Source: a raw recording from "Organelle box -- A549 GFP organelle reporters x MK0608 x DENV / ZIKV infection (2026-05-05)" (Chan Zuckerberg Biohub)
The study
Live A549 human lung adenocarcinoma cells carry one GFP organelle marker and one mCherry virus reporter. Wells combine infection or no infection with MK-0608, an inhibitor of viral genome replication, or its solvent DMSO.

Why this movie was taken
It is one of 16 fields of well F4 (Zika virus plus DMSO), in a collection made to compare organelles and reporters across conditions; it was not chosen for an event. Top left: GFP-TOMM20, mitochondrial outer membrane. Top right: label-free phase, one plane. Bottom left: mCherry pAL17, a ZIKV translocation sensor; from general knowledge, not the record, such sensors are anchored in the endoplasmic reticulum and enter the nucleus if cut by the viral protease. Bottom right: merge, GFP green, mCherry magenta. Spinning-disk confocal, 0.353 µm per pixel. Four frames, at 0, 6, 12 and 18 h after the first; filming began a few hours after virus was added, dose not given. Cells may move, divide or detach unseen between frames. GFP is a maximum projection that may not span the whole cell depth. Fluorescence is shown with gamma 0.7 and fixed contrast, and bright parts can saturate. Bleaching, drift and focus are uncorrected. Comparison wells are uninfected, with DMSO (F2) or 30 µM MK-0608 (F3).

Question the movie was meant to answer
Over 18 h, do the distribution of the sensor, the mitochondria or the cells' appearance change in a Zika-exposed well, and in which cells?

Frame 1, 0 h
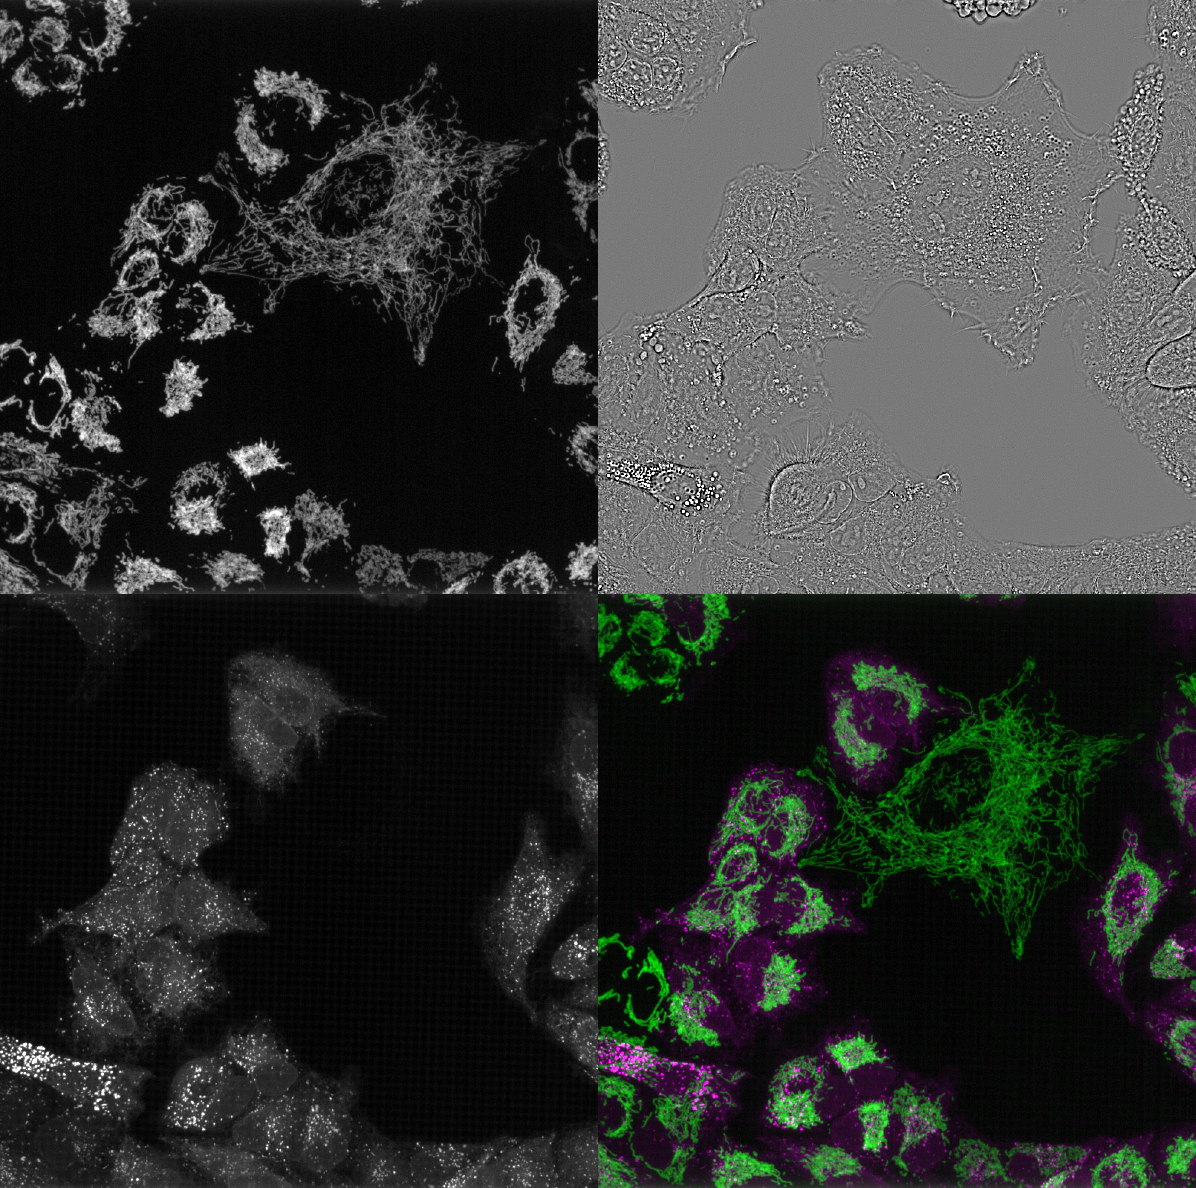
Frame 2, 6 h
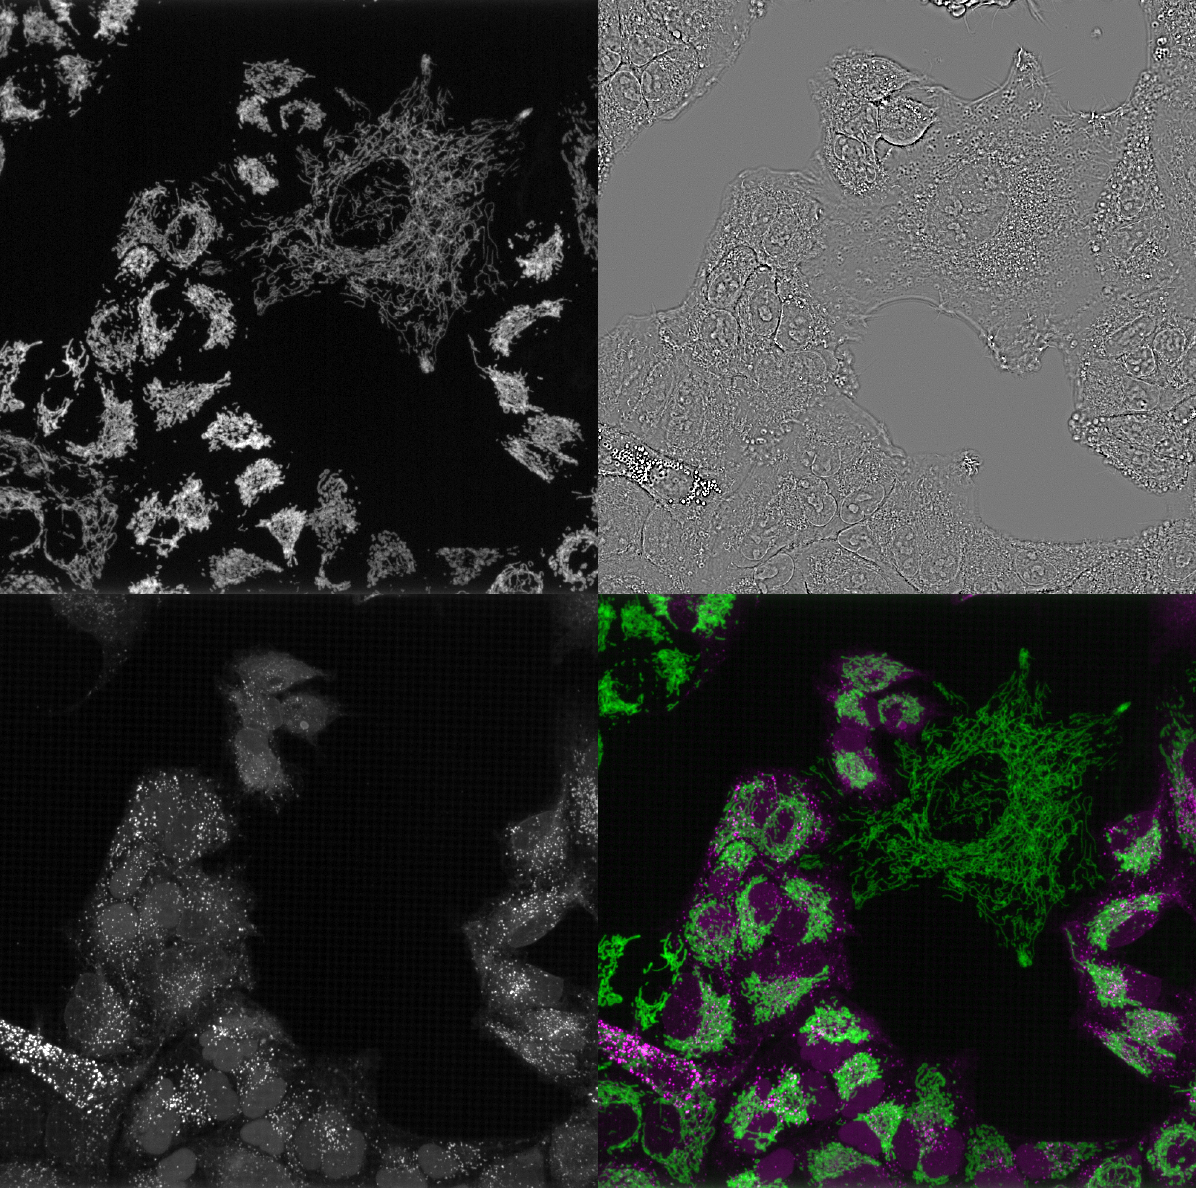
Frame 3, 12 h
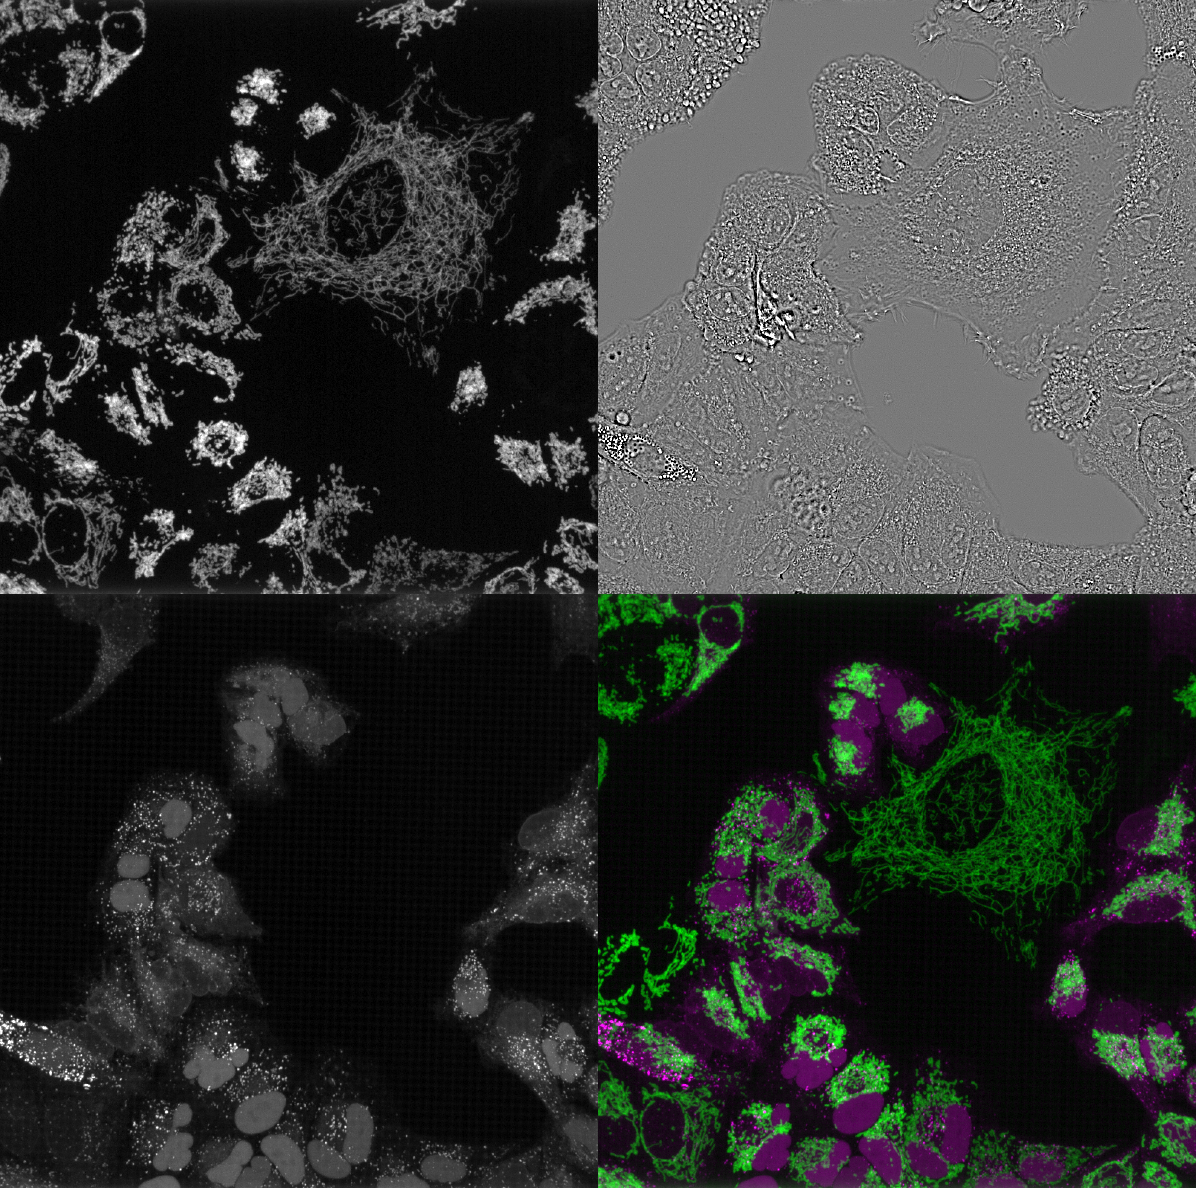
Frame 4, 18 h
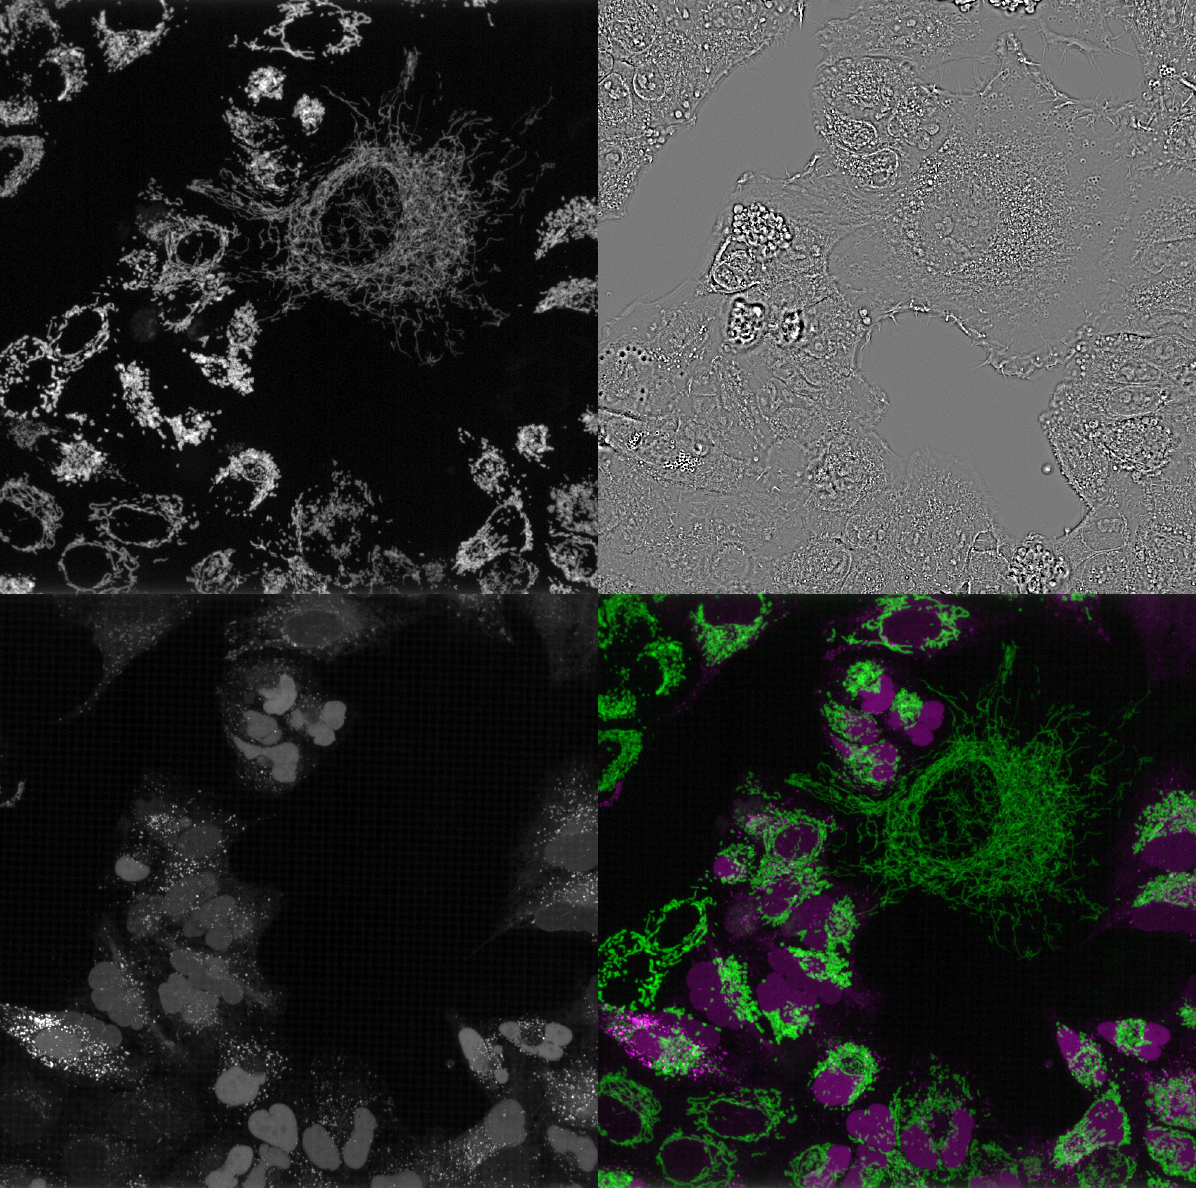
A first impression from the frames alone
Positive nuclei become C-shaped or lobed, with mitochondria packed in the hollows. Frames: nuclei filled by the sensor become indented at 12 h and more deeply hollowed at 18 h. In the small upper group, compact TOMM20 clumps sit in or against the hollows. Known: Zika replication compartments beside the nucleus can dent it [PMC8699624]. Inference: a growing ER or replication compartment may press on the nucleus and gather mitochondria in the same pocket. Shallow lobes are common in uninfected A549 cells here, but hollows this deep were not seen in the three uninfected fields checked. Several touching nuclei could look the same.

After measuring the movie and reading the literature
Dented, mitochondria-hugging nuclei in a Zika-exposed well
In one small group of Zika-exposed cells, two of four sensor-filled nuclei became deeply hollowed with mitochondria against the hollow, but the cause is untested, at least one uninfected nucleus is hollowed as deeply, and dented nuclei beside Zika replication sites are already published.

What matters most is what could not be tested. There is no DNA, lamin, ER or viral stain, no 3D view, no infected MK-0608 well with this marker, and no valid frequency comparison with uninfected cells. Cause and mechanism are therefore open.

What is seen is narrow. Beside the giant cell, two cells with rounded nuclei at 0 h become a cluster of four nuclei that fill with sensor by 12 h. At 18 h, two of four are deeply hollowed (6.2 and 4.5 um), one is moderate and one is not hollowed. Only the lower nucleus is deep at every threshold; the right-hand one may be separate pieces. TOMM20 is about two to three times its surroundings in the two deep hollows, but the right-hand enrichment disappears at a higher threshold and the moderate nucleus has almost none. Phase edges follow the nuclear outlines and the sensor is not saturated, so the shapes are not a display effect. A maximum projection could still place mitochondria above or below the nucleus into the hollow.

The pattern is not general. Automated contours flagged 11 of 102 nucleus-frames in three Zika fields, but viewing them left one clean C-shaped nucleus with mitochondria inside, in F4_4, and about three lobed ones. The routine both over- and under-calls, so this is no rate. Depth did not follow nuclear sensor level; mitochondria favoured the hollow side in one of six field-times; and TOMM20 enrichment was as common at shallow outlines as at deep ones.

Nor is it unique to infection. In uninfected F2_9 one hand-traced nucleus has a 5.2 um hollow holding mitochondria, and a three-lobed profile reaches 6.6 um if it is one nucleus. This contradicts the first reader's statement that such depth was not seen in uninfected cells. Faint outlines there make such nuclei easy to miss. The traces were selected, not blind.

The likeliest account, at about even odds, is a perinuclear viral or aggresome-like assembly adding to ordinary A549 lobulation. That is inferred from literature: Zika compartments beside bean-shaped nuclei (PMC8699624), and one-sided replication sites in A549, with mitochondria condensing onto them in West Nile infection (PMC13288479). Baseline lobulation alone is the main rival; fragmented or touching nuclei and crowding remain possible.

The record reports none of this. Only the live timing of mitochondria and hollowing in Zika-infected A549 was not found in print, and four frames of one well do not establish it. Blind scoring of DNA-stained nuclei, with ER and dsRNA, against uninfected and MK-0608-treated infected wells would decide.

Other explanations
1. Baseline A549 lobulation with normal juxtanuclear mitochondria, more visible where the sensor fills the nucleus as a bright solid. About 30% as main cause. For: F2_9 nuclei at 5.2 um and possibly 6.6 um. Against: the group changed from rounded to hollowed over 18 h, though nuclei cannot be linked one to one from 0 h because cells doubled.
2. Touching nuclei, or fragments after faulty division. About 15% for the upper group, mainly the right-hand nucleus, whose bridge vanishes at higher thresholds; cells went from two to about four by 6 h. Against: the lower nucleus keeps one contour at thresholds 58-72.
3. Early death, shrinkage or crowding. About 5% as main cause. For: rounded, vesicular cells nearby at 18 h. No death marker, so not excluded.
4. Display or projection artefact. Under 5% for the lobed outlines: phase edges follow them at 18 h. Not excluded for the placing of mitochondria 'in' the hollow: a maximum projection can show mitochondria above or below a nucleus as if level with it.
These can coexist.

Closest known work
Nearest: PMC8699624 (opened). ZIKV gathers ER into a compartment beside the nucleus in 79% of infected cells at 24 h, and the nucleus is typically concave and bean-shaped. Same nuclear effect, with viral and ER stains; the passages found do not describe mitochondria in the hollow, and the word search found no A549 passage.
PMC13288479 (opened). A549 cells with WNV or ZIKV; replication sites on one side of the nucleus in an aggresome-like body; mitochondria condensed with them by 30 h in WNV. Same cell line and mitochondrial clumping; the mitochondrial image is WNV and fixed, and nuclear hollows are not described in the passages read.
PMC10754076 (opened): live flavivirus ER clusters converging near the nucleus; word search found no nuclear indentation or mitochondrial result.
PMC9640912 (opened): ER-anchored reporter released to the nucleus by viral protease; same kind of sensor, no hollowing in passages read.
PMC10766649 (opened), PMC13517270 (opened): no matching nuclear-shape passage.
PMC12968617 (not opened; abstract): vimentin cage in DENV and ZIKV.
Left as new: only live timing of mitochondria against nuclear hollowing in ZIKV-infected A549, not established here.

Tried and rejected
Automated nuclear contours: rejected as a frequency measure after viewing the results. Of 11 'deep' F4 outlines only 1 is a clean hollow, while upper-group hollows were cut off. All 13 objects returned in uninfected fields appear to be cytoplasm, partial or rounded-cell outlines, so their depths (1.1-5.6 um) are not used; a check's uninfected figures are likewise void.
Hollow-side mitochondria test: 1 of 6 field-times at p below 0.05, one had negative mean (-0.37). Depth against sensor level: none significant, mixed signs.
Compact bright mitochondrial clumps at 18 h: 1, 2, 3 in F4 fields against 3, 0, 0 in uninfected, no clear difference. In the upper group, clumps shrank from 176-209 um2 (0 h) to 65-119 um2 (12 h) and brightened from about 120 to 143-149, but cells doubled, and two clumps were back to 104-109 at 18 h.
Hand traces of controls were neither blind nor a sample: four candidate nuclei chosen for lobed shape.

